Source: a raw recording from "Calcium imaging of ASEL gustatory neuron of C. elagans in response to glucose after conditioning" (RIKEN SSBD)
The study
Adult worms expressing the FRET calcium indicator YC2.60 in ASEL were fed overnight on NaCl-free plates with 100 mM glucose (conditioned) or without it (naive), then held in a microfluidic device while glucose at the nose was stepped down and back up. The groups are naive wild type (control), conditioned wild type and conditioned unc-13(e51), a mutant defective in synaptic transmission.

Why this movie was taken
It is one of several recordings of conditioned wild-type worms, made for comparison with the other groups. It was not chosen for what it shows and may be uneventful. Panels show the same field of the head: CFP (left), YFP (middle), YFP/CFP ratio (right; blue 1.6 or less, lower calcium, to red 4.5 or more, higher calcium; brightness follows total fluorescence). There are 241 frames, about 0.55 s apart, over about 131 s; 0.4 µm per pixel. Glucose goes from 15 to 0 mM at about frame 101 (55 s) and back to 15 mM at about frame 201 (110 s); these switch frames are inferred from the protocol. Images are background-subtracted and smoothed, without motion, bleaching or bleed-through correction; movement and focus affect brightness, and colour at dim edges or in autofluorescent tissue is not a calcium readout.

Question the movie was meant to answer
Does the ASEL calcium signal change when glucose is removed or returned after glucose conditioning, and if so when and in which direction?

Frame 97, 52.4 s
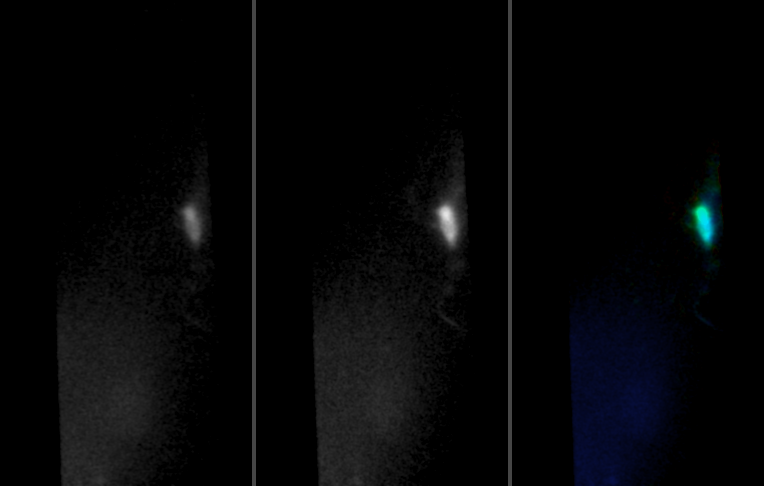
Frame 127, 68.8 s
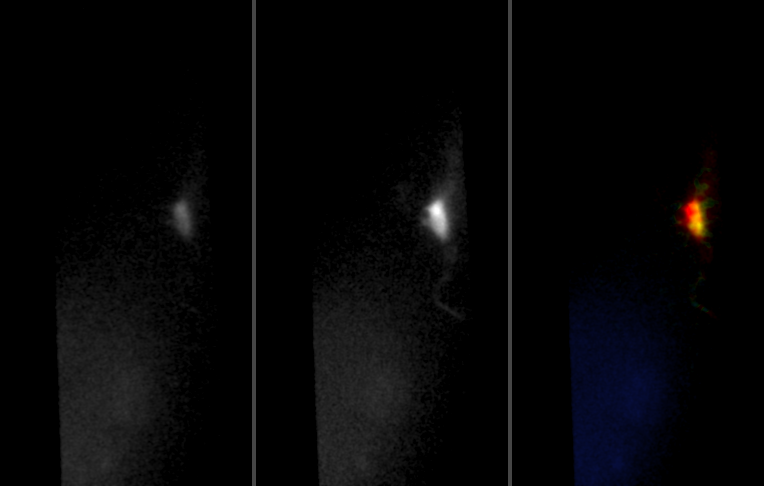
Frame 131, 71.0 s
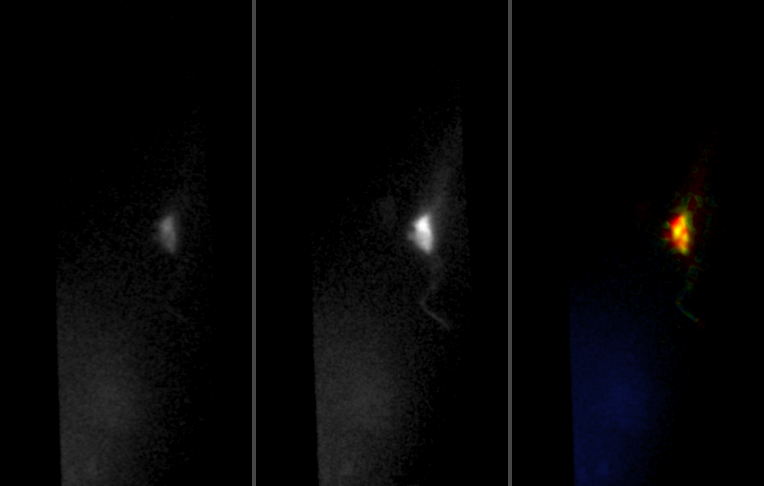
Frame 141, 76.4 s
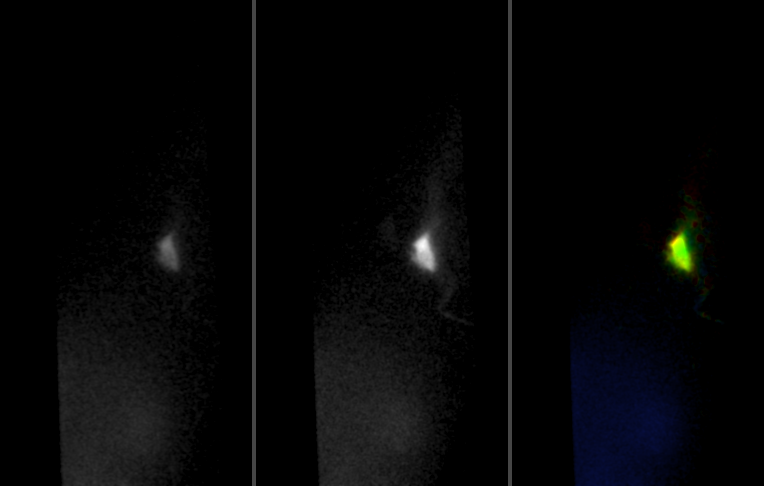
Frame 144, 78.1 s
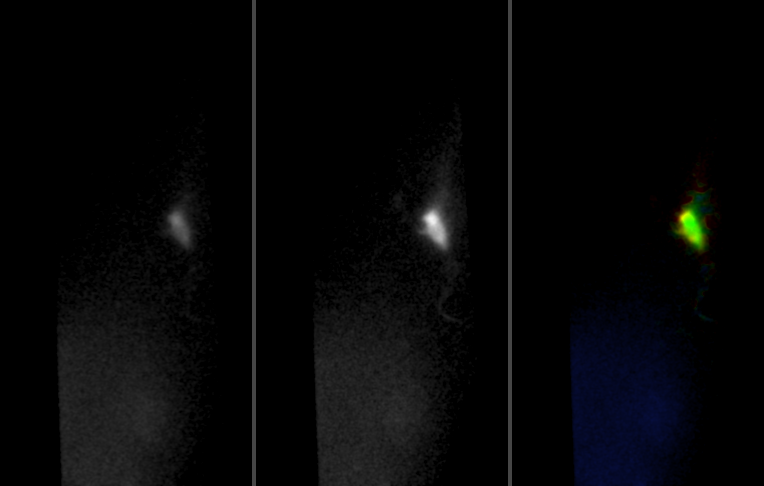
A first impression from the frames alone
ASEL behaves as an OFF cell for glucose, although it is an ON cell for salt. Seen in frames: the soma ratio is flat near 2.4 up to the inferred removal, reaches 3.2 in the next frame, passes 4 by 56.8 s, peaks near 4.4 and stays above 4 to about 75 s. It falls from the first frame after the inferred return. YFP and CFP change in opposite directions and the low-ratio tissue behind does not follow. Established knowledge: ASEL depolarises when NaCl rises. Inference: one sensory cell may carry opposite signs for two attractants, so glucose cannot simply feed the salt ON pathway in the same direction. Two naive recordings also rise in this frame, so the sign does not require conditioning. The polarity may be known to the authors; the background given here does not state it.

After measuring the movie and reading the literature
Taste neuron switches on when glucose disappears
In five of six recordings a worm taste neuron, known from other work to be activated by rising salt, became active within two frames of the inferred moment when glucose was taken away, as the paper behind these recordings already reports.

The tests that would settle the cause, a mock switch, a glycerol-only step and a salt step in the same worm, cannot be run on these movies. What can be seen is a response locked to the inferred time of glucose removal.

ASEL is one of the worm's paired salt-tasting neurons. In this conditioned wild-type worm its soma YFP/CFP ratio goes from 2.45 at frame 101 to 3.22 at 102 and 4.16 at 105, peaks at 4.46, and stays at 4 or above to frame 136. It falls after frame 201 to 1.88. CFP falls as YFP rises, and the tissue behind does not follow. The step is nearly three times any other in the movie. The baseline is not flat, as first described, but wanders between 2.1 and 3.4, and the high state oscillates.

Across the six movies analysed, the ratio is higher during glucose absence in six of six. A locked onset larger than any other step is seen in five of six: two conditioned wild type, two naive and one of two unc-13 mutants. The other unc-13 worm rises about five frames late, no more strongly than it fluctuates, and its two channels do not move oppositely. Clear opposite channel changes occur in four of six movies; the other unc-13 worm is weak in this respect. The fall at glucose return is less distinctive: over 20 frames it is the largest drop in four of six movies, and over 10 frames in none, though those comparisons include part of the same slow decline.

The sign therefore does not need conditioning in the two naive worms examined. Independence from unc-13 is clear in only one movie here, though the authors report it for their group. That glucose itself is the cause, and that ASEL senses it directly, are inferences. The published buffer contains no added sodium chloride; its osmolarity was adjusted with glycerol, which leaves added glycerol as a small untested rival. ASER's reported silence argues against a general flow effect. Neuropeptide input remains open.

Smoothing, background subtraction and slight display clipping are unlikely to create the step: it appears at frames 101-103 in five worms, and clipping would lower the ratio.

None of this is new. The source paper, PMC10503759, says in its abstract that ASEL activity increases when glucose decreases. It reports the sustained high calcium, rapid fall on return and similar initial activation in naive worms, and discusses the opposite signs for sodium and glucose as a possible basis of opposite learned behaviours. The finding is real and already the authors' own; nothing beyond single-worm detail remains.

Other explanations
1. Motion, focus, clipping or bleed-through: 0.02. Against: opposite channels in 4 of 6, stable tissue ratio in the main movie, different movement in each worm, same timing. Display clipping averages 0.1-0.35% of soma pixels (worst frame 10%), and would lower, not raise, the ratio. For: unc-13_4 lacks reciprocity.
2. Spontaneous fluctuation: 0.01 for the set. Against: onset at frames 101-103 in 5 of 6, each step above all others in its movie. For: strong fluctuations in conditioned WT and unc-13_4; in the latter it cannot be excluded for the onset.
3. NaCl carry-over: 0.02. The published buffer has no added NaCl; untested here.
4. Osmolarity: 0.03. Osmolarity was adjusted to 350 mOsm with glycerol.
5. Added glycerol, flow or another switching effect: 0.06. If each solution was matched with glycerol, removing glucose adds it. ASER silence argues against a generic effect, not an ASEL-specific one. No mock or glycerol-only step found in the passages read.
6. Input from other neurons: about 0.2 as a contributor. The unc-13 response argues against fast synapses; the authors leave neuropeptides open.

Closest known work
PMC10503759 (opened): the source paper and nearest result; same neuron, stimulus, sign, groups and interpretation. Left over here: only single-worm detail (unstable baseline, oscillating high state, one late unc-13 onset), not claimed as new. PMC6401061 (not opened, abstract): NaCl at the nose depolarises ASEL; salt only. PMC6333676 (not opened, abstract): ASEL and ASER with NaCl changes; salt only. PMC9232122 (not opened, abstract): odour response sign inverts in AWC by context; different neuron, context-dependent.

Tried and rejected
Raw, background-subtracted and hue-decoded ratios have the same time course, though background subtraction raises the level in naive_14, condWT_11 and unc-13_8. No duplicate frames. Main-movie soma area 285-368 px. The first tracker left the soma in unc-13_4 frames 138-152; a second tracker fixed this (area 282-522 px) and gave the same conclusions. My first draft said the FRET change was reciprocal in all six movies; it is clear in four. Conditioned WT_4 and WT_6 were not opened (five-movie limit). Further searches gave only the source paper and distant parallels.
Could processing have produced it? The panels are not projections. Smoothing and per-frame background subtraction could blur or offset ratios, but should not make a step at one frame in several worms; the frame-wise summary is a soma mean. Switch frames are inferred, not recorded.

